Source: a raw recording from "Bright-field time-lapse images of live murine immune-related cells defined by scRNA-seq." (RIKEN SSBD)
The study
Single live mouse cells were filmed in bright field, then isolated by an automated cell picker and profiled by single-cell RNA sequencing, which gave each cell its type. One set covers three cell lines (T cell, leukemia, hematopoietic progenitor); another covers primary blood CD4+ T, CD8+ T and B cells.

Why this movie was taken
It is one recording of many, in a collection pairing live images with sequencing-defined cell types. It shows one cell assigned to the T cell line, imaged in a mixture of the three lines (inferred from the file name). Single greyscale panel, Nikon Ti2-E, 20x objective, one focal plane. There is no reporter; brightness is optical contrast and depends on focus. No treatment or stimulus is recorded; medium, temperature and substrate are unknown. 30 frames, 1 min apart, 0 to 29 min; none dropped or averaged. The field is a 32 x 32 µm crop, enlarged 4x (bicubic) to 0.08 µm per pixel, so fine detail is limited by the original 0.32 µm pixels. Contrast is fixed. The crop appears re-centred on the cell in each frame (inferred), so travel cannot be read.

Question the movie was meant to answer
No specific question is recorded for this cell; what can be asked is whether its outline, size and internal texture change over 29 min, and if so how and when?

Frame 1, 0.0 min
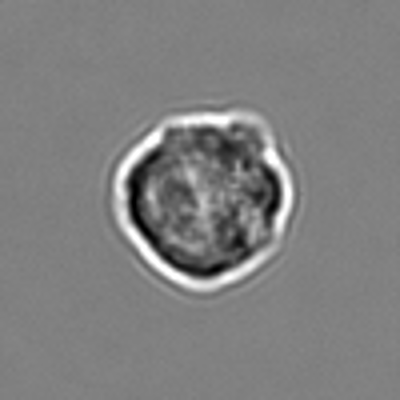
This cell, assigned to a mouse T cell line, is a single lymphoid cell whose shape reflects a balance between cortical tension and local protrusion. In such cells, actomyosin beneath the membrane pulls the surface toward a sphere, while actin polymerisation pushes out ruffles, and blebs form where the membrane detaches from a weakened cortex. A large nucleus usually fills much of the volume, crowding mitochondria and vesicles into the remaining cytoplasm. With no reporter or recorded stimulus, the movie can test only whether outline, size and texture change over 29 min; it cannot identify the molecules responsible.

At the start the cell is intact and mostly rounded, about 13 µm across, large for a resting lymphocyte but plausible for a cycling line. Its cortex is not uniform: much of the surface is a smooth, taut arc, whereas one sector is flattened, with a low shoulder-like bulge bounded by a notch. That bulge is probably a ruffle or broad bleb, and one frame cannot say whether it is growing or retracting. A smoother rounded region away from the bulge may be the nucleus, and the coarser, mottled side may be organelle-rich cytoplasm, suggesting polarity, though refraction in one focal plane could produce similar texture. Nothing yet indicates division or death.

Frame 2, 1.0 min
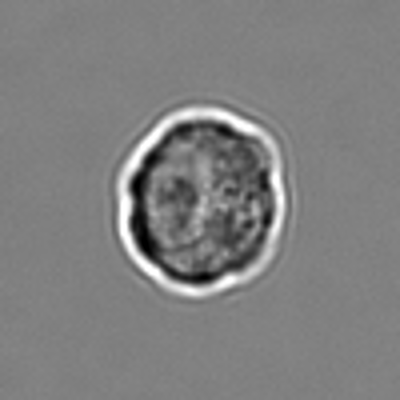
The cell remodels its cortex within a single minute, so the starting bulge was a short-lived protrusion. The sharp-cornered shoulder and its notch have given way to a lower, rounded swelling on the organelle-rich side, and the flattened sector beside it now curves outward. Shallow dents have appeared elsewhere, including on the formerly smooth side. The whole cell is drawn out into an oval, roughly 0.7 µm narrower and 0.7 µm longer, about 14.4 by 12.6 µm. Probably actomyosin is pulling the old bulge in while cytoplasm is pushed toward the ends. In other cells a bleb expands in 10–30 s and is retracted over 1–2 min (PMC4632591), so one-minute sampling cannot separate a retracting bleb from a folding ruffle, and some rolling of the cell is also possible.

The interior keeps its polarity through this change. The smoother domain now has a clearer curved border and a dark internal patch, which strengthens its reading as the nucleus, perhaps with a nucleolus, while the granules stay opposite. A small focus shift could contribute to that clarity. Because the cell lengthens as it narrows, the change is one of shape, not evidence of volume loss.

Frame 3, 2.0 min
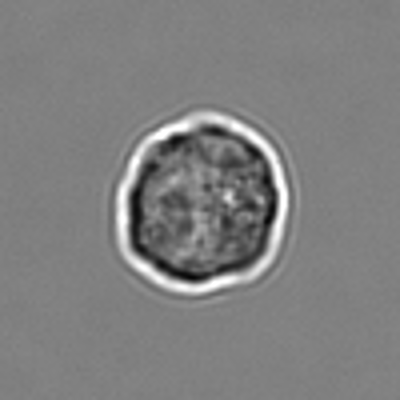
The cell partly rounds up while shifting where its cortex bulges, so protrusion remains local and brief rather than building into a stable leading edge. The swelling on the granular side has merged into a smoother arc, and the cell has shortened by about half a micrometre while widening by only 0.1 to 0.3 µm, so the oval of the minute before relaxes but does not vanish. A shallow indentation on the granular flank, toward the opposite end, stays where it was, so part of the cortex holds its shape while the rest moves. A low new peak has formed at one end, above a smooth, granule-poor pocket with a dark inner border. That is probably a shallow bleb or a ruffle folded over the cell, since organelles often lag behind fresh protrusions.

The granules stay on the same side but have rearranged among themselves, consistent with cytoplasmic movement. The presumed nucleus keeps its dark patch but loses its crisp border; a slight tilt or focus shift could do this, so it is not evidence of nuclear breakdown.

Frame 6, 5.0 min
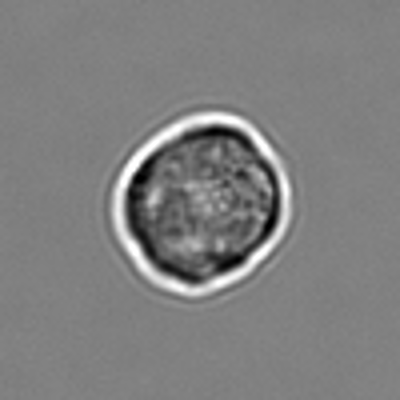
The cell pushes one end out and then pulls it back within a minute, another protrusion that fails to become a lasting front. The end with the low peak changes little at first and the cell is close to round at 3 min. By 4 min that end is drawn into a blunt taper, while the granular side forms a corner and the cell looks pear-shaped. By 5 min the taper has given way to a broad, smooth arc displaced toward the granular side, and a long straight flank lies on the nuclear side of it. The cell is shorter end to end but stretched obliquely, about 14.1 by 12.4 µm, with a small point at the opposite end. Probably cortical tension reabsorbed a bleb or ruffle before adhesion or sustained actin growth could stabilise it, and the displaced cytoplasm filled the neighbouring sector.

The dark oval patch in the presumed nucleus sharpens at 3 to 4 min, then fades as bright grains appear near the cell centre, while dark granules remain on their original side. Cytoplasm may have moved across the nucleus, but the cell could also have rolled or shifted in focus, so the nuclear reading stays tentative. Nothing suggests lasting shrinkage or division.

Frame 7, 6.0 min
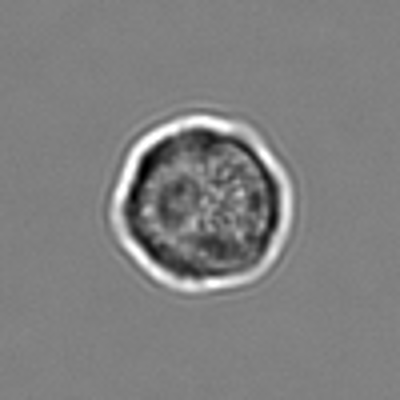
The cell draws in its small end point and fills out the flank beside it, so cortical relaxation at one site is again paired with bulging at the next. The point has flattened and the straight edge between it and the granular side now curves outward. The cell is about half a micrometre shorter at nearly unchanged width. Low facets and a shallow dent near the opposite end show that the cortex is still uneven. Probably actomyosin tension moved cytoplasm into the neighbouring sector; rolling could give a similar outline.

The dark oval patch is back on the smoother side, about 3 by 4 µm with a darker spot inside. Its fading at 5 min was therefore probably a focus or orientation change rather than loss of a structure. At that size it fits a large nucleolus better than a whole nucleus, though a vacuole is possible. Fine grains now fill the centre and granular half, so polarity persists, but sharper focus may account for much of the added texture.

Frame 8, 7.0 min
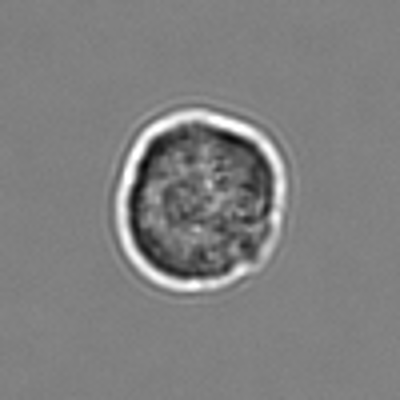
The cell reshapes its cortex mainly on the granular side, where a short sector now looks structurally different from the taut surface around it. This sector, about 5 µm long, is flattened with a faint edge and a notch at each end, and a dark arc curves inward from one notch. A thin ruffle or shallow bleb beside an infolded cortex would produce this, though one frame cannot show whether it is extending or being pulled in. It resembles the notched bulge at the start, so the cell probably keeps making such protrusions.

Elsewhere the cortex rounds up: the corner on the smoother side is gone and the straight flank beside it is now curved. The cell is about 0.9 µm narrower but about 0.4 µm longer, so redistribution or rolling can explain much of the change without volume loss.

The dark oval has broken into mottled texture, yet the coarser texture still lies on the granular side. Because the whole interior changed together, rolling or refocusing is likelier than nucleolar loss, and the polarity survives even though the individual granules look more scattered.

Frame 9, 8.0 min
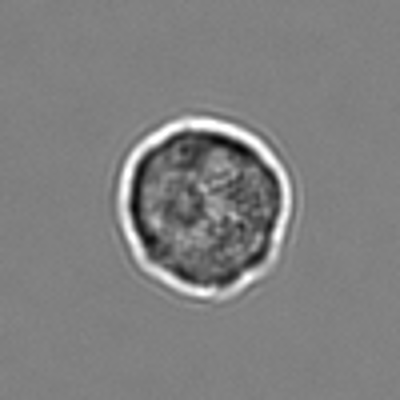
The cell resolves the notched sector on its granular side within a minute, so this protrusion was as brief as the earlier ones. The thin, faint edge and inward-curving arc are gone, replaced by a continuous rim with a low corner. Probably actomyosin reassembled beneath a shallow bleb and pulled it in, or a ruffle folded back, though rolling could also move the structure out of the focal plane. Remodelling spreads to neighbouring cortex: the flank across the end from that sector, smoothly curved before, is now flattened and slightly indented, leaving a blunt bulge between the two. Width and length change by only about 0.2 µm, which fits redistribution rather than volume loss.

Fine granules again stand out on one side, and a dark patch about 3 µm across, now with a paler centre, lies on the smoother side where it has been since the start. The patch's changing interior leaves its nucleolar identity unsettled.

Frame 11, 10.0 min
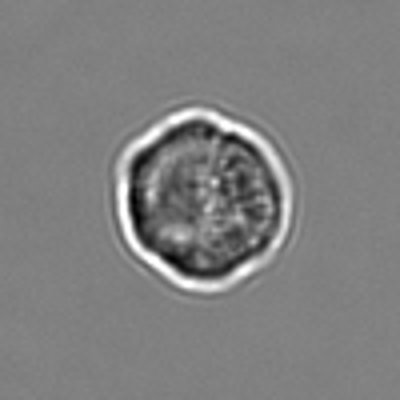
The cell pushes out a blunt peak at the end opposite the earlier blunt bulge. Unlike several previous protrusions, this one outlasts a single frame. It appears by 9 min beside a concave flank on the granular side. By 10 min it is broader, with a sharper notch on that flank, while the flank toward the smoother side has also dipped inward, leaving a shoulder. Dents around the opposite end add to a lobed outline. Cortical contraction between weaker or protruding sectors would explain this pattern, and the small overall size change fits redistribution of cytoplasm. The notch has no matching furrow across the cell, so it does not indicate division.

Coarse granules remain on their side, supporting persistent polarity. The dark patch sharpens at 9 min, then fades into a wider, smooth domain with a pale curved outer border by 10 min. That domain is probably the nucleus, but the patch's rapid changes still favour tilt or focus over nucleolar remodelling.

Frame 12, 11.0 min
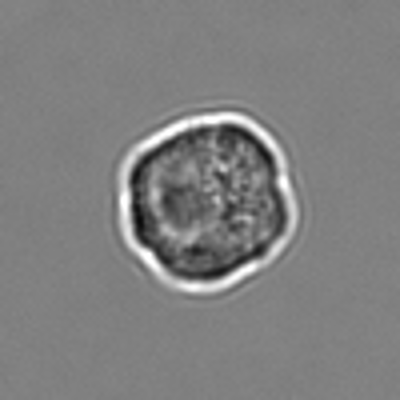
The cell gives up its end peak as a distinct point and moves the strongest bending further along the granular side, so this longer-lived protrusion also fails to become a leading edge. The peak has spread into a broad shoulder that fills the old notch, while a new dent sits 6 to 7 µm further down the granular flank with a low bulge beyond it. The cell is slightly wider and shorter, which fits displaced cytoplasm. The peak and dent may have travelled round the cortex as one contraction, or one pair may have relaxed as another formed; one-minute sampling cannot tell. Rotation of the whole cell in the plane is less likely, because the smooth domain keeps its side and the dent near the opposite end, on the nuclear side, stays put and sharpens.

The smooth domain now has a pale, nearly complete curved border, roughly 5 to 6 µm across, around the dark patch. That fits an off-centre section through a nucleus, but it is small for a whole one: lymphocytes have a large nucleus relative to their cytoplasm (PMC10521707), and a 5 to 6 µm sphere would fill less than a tenth of a 13 µm cell. The border may therefore mark only part of the nucleus, or the optics around a dense body inside it. Granules remain outside it, preserving polarity.

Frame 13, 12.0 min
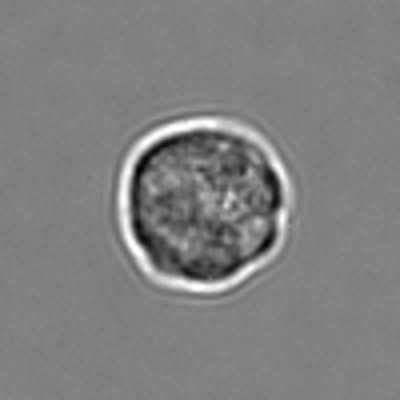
The cell smooths its cortex over the shoulder and the nuclear side, while the indentation on the granular flank sits about 2 to 3 µm further toward the opposite end. The low bulge beyond it has narrowed into a small lobe. This second step in the same direction is what a contraction travelling around the cortex would give, but it is less than half as long as the step before, so separate neighbouring dents remain equally possible. Whole-cell rotation fits less well, because the concavity beyond the lobe stays put. A dark line runs inward from the notch beside a smooth, granule-poor pocket, suggesting a folded cortex at the neck of a bleb, or an overlapping ruffle.

The shoulder's faint outer rim may be a thin protrusion or tilted membrane. The cell is only 0.3 to 0.5 µm smaller in each direction, too little to show volume loss. The nuclear border dissolves into mottling as texture changes throughout, so tilt or refocusing is likelier than nuclear change.

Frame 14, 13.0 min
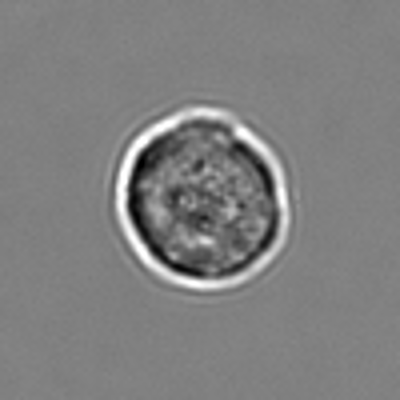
The cell starts a new local protrusion and relaxes the cortex that was indented before. At the end near the earlier peak, it raises a low, granule-poor cap about 4 to 5 µm wide, bounded on the granular flank by a sharp notch where the rim breaks step. The cap's abrupt shoulder and weak inner edge fit a shallow bleb lifting off the cortex, though an overlapping ruffle could look similar.

Meanwhile the granular-flank indentation has filled in to leave only a faint flattening, its small lobe and the concavity beyond are gone, and the nuclear side is rounder too. The indentation has not stepped further round the cell but has faded near where it stood, so dents that form and relax in place explain the sequence better than a travelling wave. The cell is about 0.7 µm longer at similar width, consistent with redistribution.

The interior loses its earlier layout: fine dark grains lie across the centre, the granular side is barely coarser than the nuclear side, and the darkest patch sits about 1 µm from the cell centre instead of nearly 2 µm. The cell has probably tilted out of the plane, though refocusing could contribute and a shift of the nucleus is not excluded.

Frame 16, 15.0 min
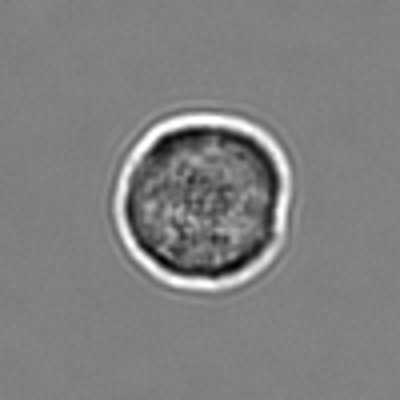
The cell withdraws its end cap within a minute, then bends inward again on the granular flank, so it still turns over short-lived protrusions without building a front. By 14 min the cap and its notch have merged into a smooth, taut arc, and the granular flank bulges toward the opposite end under a thinner, fainter rim. By 15 min that bulge is drawn in, leaving the cell nearly round with a shallow dent and small step on the same flank. The dent lies within about 1 µm of the one at 12 min, so this patch of cortex contracts, relaxes and contracts again. Probably cortical actomyosin pulled in the cap and displaced cytoplasm toward a weaker sector before the patch tightened. The cell is about 0.5 µm shorter and slightly wider than at 13 min, consistent with redistribution.

A dark patch, about 4 µm across, lies close to the cell centre at 14 min and breaks into fine grains by 15 min. Over these two frames the coarser texture is on the former nuclear side, the reverse of the usual layout. That is more than blurring: the cell has probably tilted or rolled partly out of plane, bringing a different section into focus, so polarity cannot be read here.

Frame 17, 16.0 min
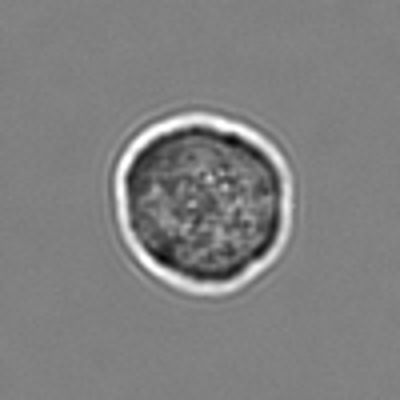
The cell relaxes the cortex it had just indented and tightens it at other sites, so contraction is still local and short-lived. The dent and step on the granular flank have filled into a smooth arc, while a shallow dent now lies about 4 µm further toward the opposite end, beside a low bulge. A second small dent appears near the end where the cap formed, and the nuclear side flattens into straighter facets. The first shift alone could be a travelling contraction, but simultaneous changes at separate places fit patchy actomyosin activity better. Overall size is nearly unchanged, consistent with redistributed cytoplasm.

Inside, a few bright, refractile grains, probably vesicles or lipid droplets, have come into view near the centre, and a grain-poor zone lies beneath the former cap end. Granules are again coarser on the granular flank, weakly supporting polarity, but a focus change or rolling could produce the same pattern, and no clear nuclear border is visible.

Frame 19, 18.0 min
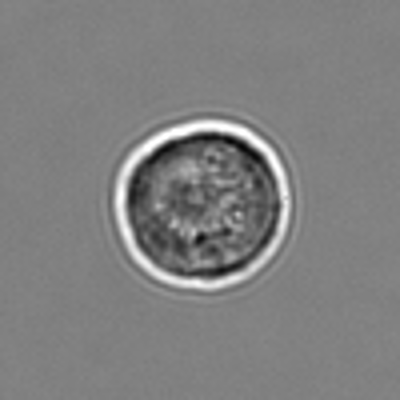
The cell relaxes most of its uneven cortex and becomes rounder, after contraction briefly shifts to the nuclear side. At 17 min the flank between that side and the opposite end pulls nearly straight, at the site that was dented at 10 to 11 min, while the granular-flank dent shrinks to a small step. By 18 min both have filled into smooth arcs, leaving a flattened nuclear-side shoulder near the former cap end and a tiny dent at the opposite end. Patchy actomyosin tension rising and relaxing at separate sites still fits best. The cell is about 1 µm shorter at similar width, so for once it is slightly wider than long; rounding or tilt could do this and it does not show volume loss.

Inside, the dark central patch regains a paler middle and a partial border of pale material and bright grains, while coarse granules lie mainly toward the granular flank. This modestly restores the nuclear and polarity readings, although the patch is still nearer the cell centre than in the first 12 min. A dark, bar-like structure about 3 µm long appears toward the opposite end, probably clustered organelles or a fold; being off-centre and seen once, it is not evidence of a mitotic plate.

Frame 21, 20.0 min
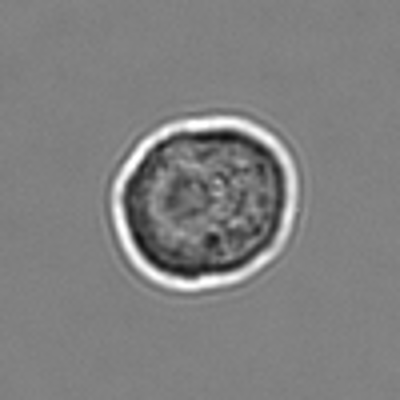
The cell loses its brief roundness and tightens its cortex again, so the calm at 18 min was a pause rather than a settled state. By 19 min the flank between the nuclear side and the opposite end has pulled straight for the second time in three minutes, with corners at each end of it, but centred 2 to 3 µm nearer the nuclear side than at 17 min. By 20 min it curves outward again. The cortex at the former cap end is flattened in both frames and the granular flank flattens toward the opposite end. Tension therefore recurs along this flank without returning to exactly the same spot, and two episodes cannot establish a rhythm. At 20 min the cell is drawn out into an oval, about 14.4 by 12.8 µm, and its width from nuclear to granular side is about 0.7 µm greater than at 18 min. The flattened end may be pressing cytoplasm sideways; flattening of the cell or focus could add to it, so it does not show growth.

Inside, the nuclear domain blurs at 19 min, then returns with a pale curved border around its dark patch and granules opposite, supporting persistent polarity. The dark bar breaks into patches, then appears as a single compact spot, which favours organelles over a mitotic plate.

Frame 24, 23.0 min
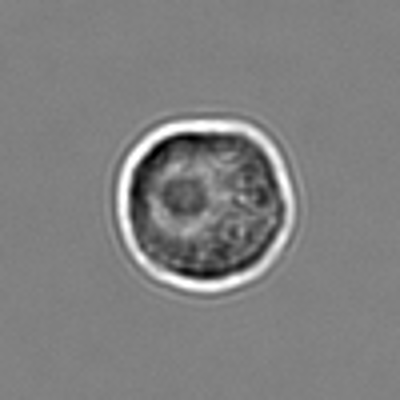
The cell keeps the cortex at its former cap end flattened, the first shape feature to outlast a few minutes. That stretch, already flat at 19 and 20 min, stays flat through 21 and 22 min, when it becomes part of a long facet, and is still flat at 23 min. The cell is correspondingly wider from nuclear to granular side than it is long. A standing band of cortical tension would explain this, though a cell tilted or resting against something could look the same. The flank between the nuclear side and the opposite end only flattens mildly, with a corner at 21 min and a small break in its rim at 22 min. At 22 min a nuclear-side bulge with a thin, faint rim appears beside the long facet, probably a shallow bleb or ruffle. By 23 min it is drawn in and the granular side forms a corner between two straight flanks. The cell narrows by about 0.6 µm, consistent with redistribution.

The dark patch, mottled at 21 and 22 min, shifts about 1 µm toward the former cap end at 22 min while the overall outline holds, so the interior can move within the cortex. By 23 min it is a sharp disc about 3.5 µm across with a pale surround, back on the nuclear side, with granules and small ring-like bodies, probably vesicles, opposite. This supports polarity and suits a large nucleolus within a nucleus, revealed by focus or tilt; a vacuole remains possible.

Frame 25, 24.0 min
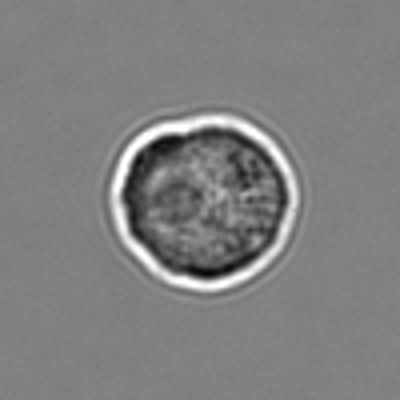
The cell deepens the flattening at its former cap end into a real indentation, while tension on the granular side relaxes. The stretch that has been flat since 19 min now dips into a shallow notch beside a low bulge about 5 µm wide, probably a broad bleb or ruffle next to a contracting patch. The corner between the two granular flanks has rounded out. The flank between the nuclear side and the opposite end flattens too, more weakly than at 17 or 19 min. A small dent at the opposite end roughly faces the notch, but both are too shallow to indicate a cleavage furrow. The cell is about 0.9 µm wider and only about 0.3 µm longer, which sideways displacement of cytoplasm, flattening or tilt could explain.

Inside, the sharp dark disc has softened into a mottled patch on the same side, and the ring-like bodies have given way to grains and short streaks opposite. Polarity therefore persists; a focus change or slight roll explains the blurring better than nucleolar loss.

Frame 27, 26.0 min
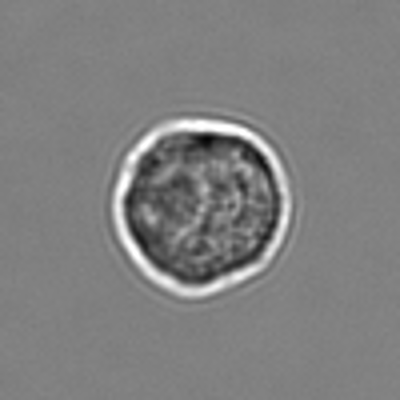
The cell releases the indentation at its former cap end and tightens its flanks instead. By 25 min the shallow notch lies about 3 µm nearer the granular side, whose shoulder bulges and outer flank flattens, making the cell boxy. A contraction may have travelled, but by 26 min this end and shoulder have rounded out, ending about seven minutes of flattening there, while a nuclear-side flank near that end and the granular flank toward the opposite end flatten. Separate patches of actomyosin tightening and relaxing explain this without a travelling wave. With the end released, the cell loses its sideways stretch: it narrows by about 0.7 µm and is again about as long as it is wide, too small a change to show volume loss. The opposite end becomes blunt-pointed, probably as cytoplasm is displaced.

At 25 min a nearly complete pale border, 5 to 6 µm across, encloses two dark spots, with granules opposite. This suits a section through part of a nucleus with more than one nucleolus, weakening the single-large-nucleolus reading, although a vacuole remains possible and the border is small for a whole nucleus. By 26 min the border is broken and a pale arc runs toward the opposite end; tilt or focus is likelier than nuclear breakdown.

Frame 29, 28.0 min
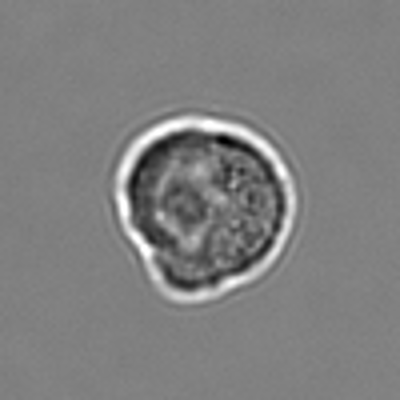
The cell squeezes the cortex on both sides of its opposite end and pushes that end outward between them. This protrusion builds over two frames. At 27 min the flank on the nuclear side turns straight as the blunt point broadens, then at 28 min it folds into a sharp notch beside a rounded lobe roughly 6 µm wide. The granular flank on the other side of the lobe, flattened since about 25 min, is also straight to faintly concave in both frames. The notch is the deepest indentation since the notched bulge at the start. At 27 min the end holds a smooth, granule-poor pocket, and by 28 min fine grains lie within the lobe. This fits a bleb filled by cytoplasm squeezed from the contracting cortex, though a broad actin-driven protrusion is possible. A small notch on the nuclear side toward the former cap end relaxes into a taut arc. The cell lengthens by about 0.7 µm at similar width.

The dark patch regains its pale border at 27 min, then looks smaller within an angular one, with granules opposite. The nuclear domain may be deformed or tilted, but its presence, undivided and outside the lobe, and the very unequal depth of the two indentations argue against division.

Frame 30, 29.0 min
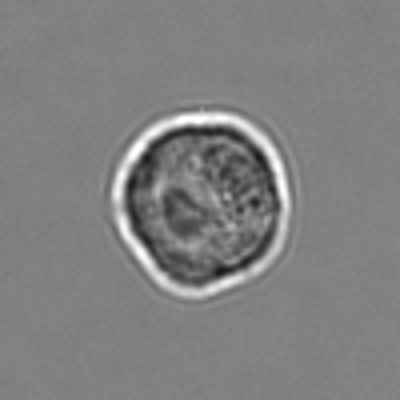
The cell reabsorbs the lobe at its opposite end, so even this protrusion, which built over two frames, fails to become a leading edge. The sharp notch between the nuclear side and that end opens into a straight flank, and the lobe merges into a blunt corner. The cortex there has probably relaxed only partly, letting cytoplasm flow back while a recovering cortex pulls in the bleb. The granular flank near this end stays flattened, as it has since about 25 min, so one stretch of cortex holds its shape while the protrusion beside it comes and goes. Width and length are nearly unchanged.

The dark patch is larger and smoother, about 4 µm across, with an angular, indented edge, and a pale band separates it from the granules. Tilt or focus may explain its shape, so its nucleolar identity remains unsettled.

Over 29 min the cell repeatedly reshapes its outline without division, a stable front or lasting shrinkage: its projected area over the last ten frames is within about 1% of that over the first ten. Its nuclear–granular polarity keeps the same orientation throughout, except for a break around 13 to 15 min, consistent with a living, polarised cell that does not tumble freely; the molecular cause remains unknown.

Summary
This lymphoid cell probably keeps its rounded shape through actomyosin tension beneath the membrane, while weak or actin-pushed sectors bulge until the cortex pulls them in. It stayed about 13 µm across and remodelled its surface throughout. Protrusions were brief: notched sectors at 0 and 7 min were gone a minute later, a peak at 9 to 10 min had spread into a shoulder by 11 min, a granule-poor cap at 13 min was withdrawn by 14 min, and a lobe built over 27 to 28 min was reabsorbed by 29 min. This pace fits blebs, which in other cells expand in 10–30 s and retract over 1–2 min (PMC4632591). Some indentations lasted longer. The former cap end was flat from 19 to 25 min, while the cell was mostly wider than long, and the granular flank near the opposite end was flattened at 1–4, 10–12 and 25–29 min. Granules stayed opposite a smoother, probably nuclear domain except at about 13–15 min, when the layout was lost or reversed and the dark patch lay nearer the centre. The cell showed no division, lasting shrinkage or stable front.

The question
The movie answers partly. Outline clearly changes, with protrusions usually lasting one or two minutes and flattened stretches up to about seven: compare the notched sectors at 0 and 7 min and the cap at 13 min with the smooth outline at 18 min. Projected width and length fluctuate by up to about 1 µm between frames, and area by about 2%, without a clear lasting trend; volume cannot be measured in one plane. Texture changes too, from centred grains at 13–15 min to a pale-bordered dark patch with granules opposite at 23 and 25 min, but focus or tilt may cause much of this. One-minute sampling can miss faster events, and without reporters the movie cannot show which molecules drive the changes.

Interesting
1. Some stretches of cortex hold an indentation for minutes while protrusions beside them turn over. The granular flank near the opposite end is the most often flattened, and the former cap end stays flat for about seven minutes; the flank between the nuclear side and the opposite end tightens more briefly, at 10–11, 17, 19 and 27–29 min. This could mean local myosin enrichment, a stiffer cortex or contact with the substrate. Confidence is moderate to low: such persistence is unlikely if dents fell at random angles from minute to minute, but it is one cell and the result weakens when the outline is drawn differently. Test with myosin and F-actin reporters at 1–5 s intervals, with and without ROCK inhibition.

2. The cell keeps a nuclear–granular polarity, in an almost fixed direction, without a lasting front. A freely floating cell should turn, so it may be weakly held, and large rolls are unlikely to explain most shape changes; the 13–15 min break looks like a temporary tilt. Confidence is moderate for the asymmetry, low for the cause. Label nucleus, centrosome and mitochondria, then compare plain with ICAM-1-coated surfaces, with or without chemokine.

3. The dark patch varies from a disc at 23 min to two spots at 25 min and an angular shape at 29 min, inside a pale border of 5 to 6 µm. That border is small for a whole lymphoid nucleus, since lymphocytes have a large nucleus relative to their cytoplasm (PMC10521707). The patch could be nucleoli, which are denser than nucleoplasm and cytoplasm in other cell lines (PMC7732746), part of a nucleus, or a vacuole. Confidence in its identity is low. Test with live DNA and nucleolar labels in z-stacks.

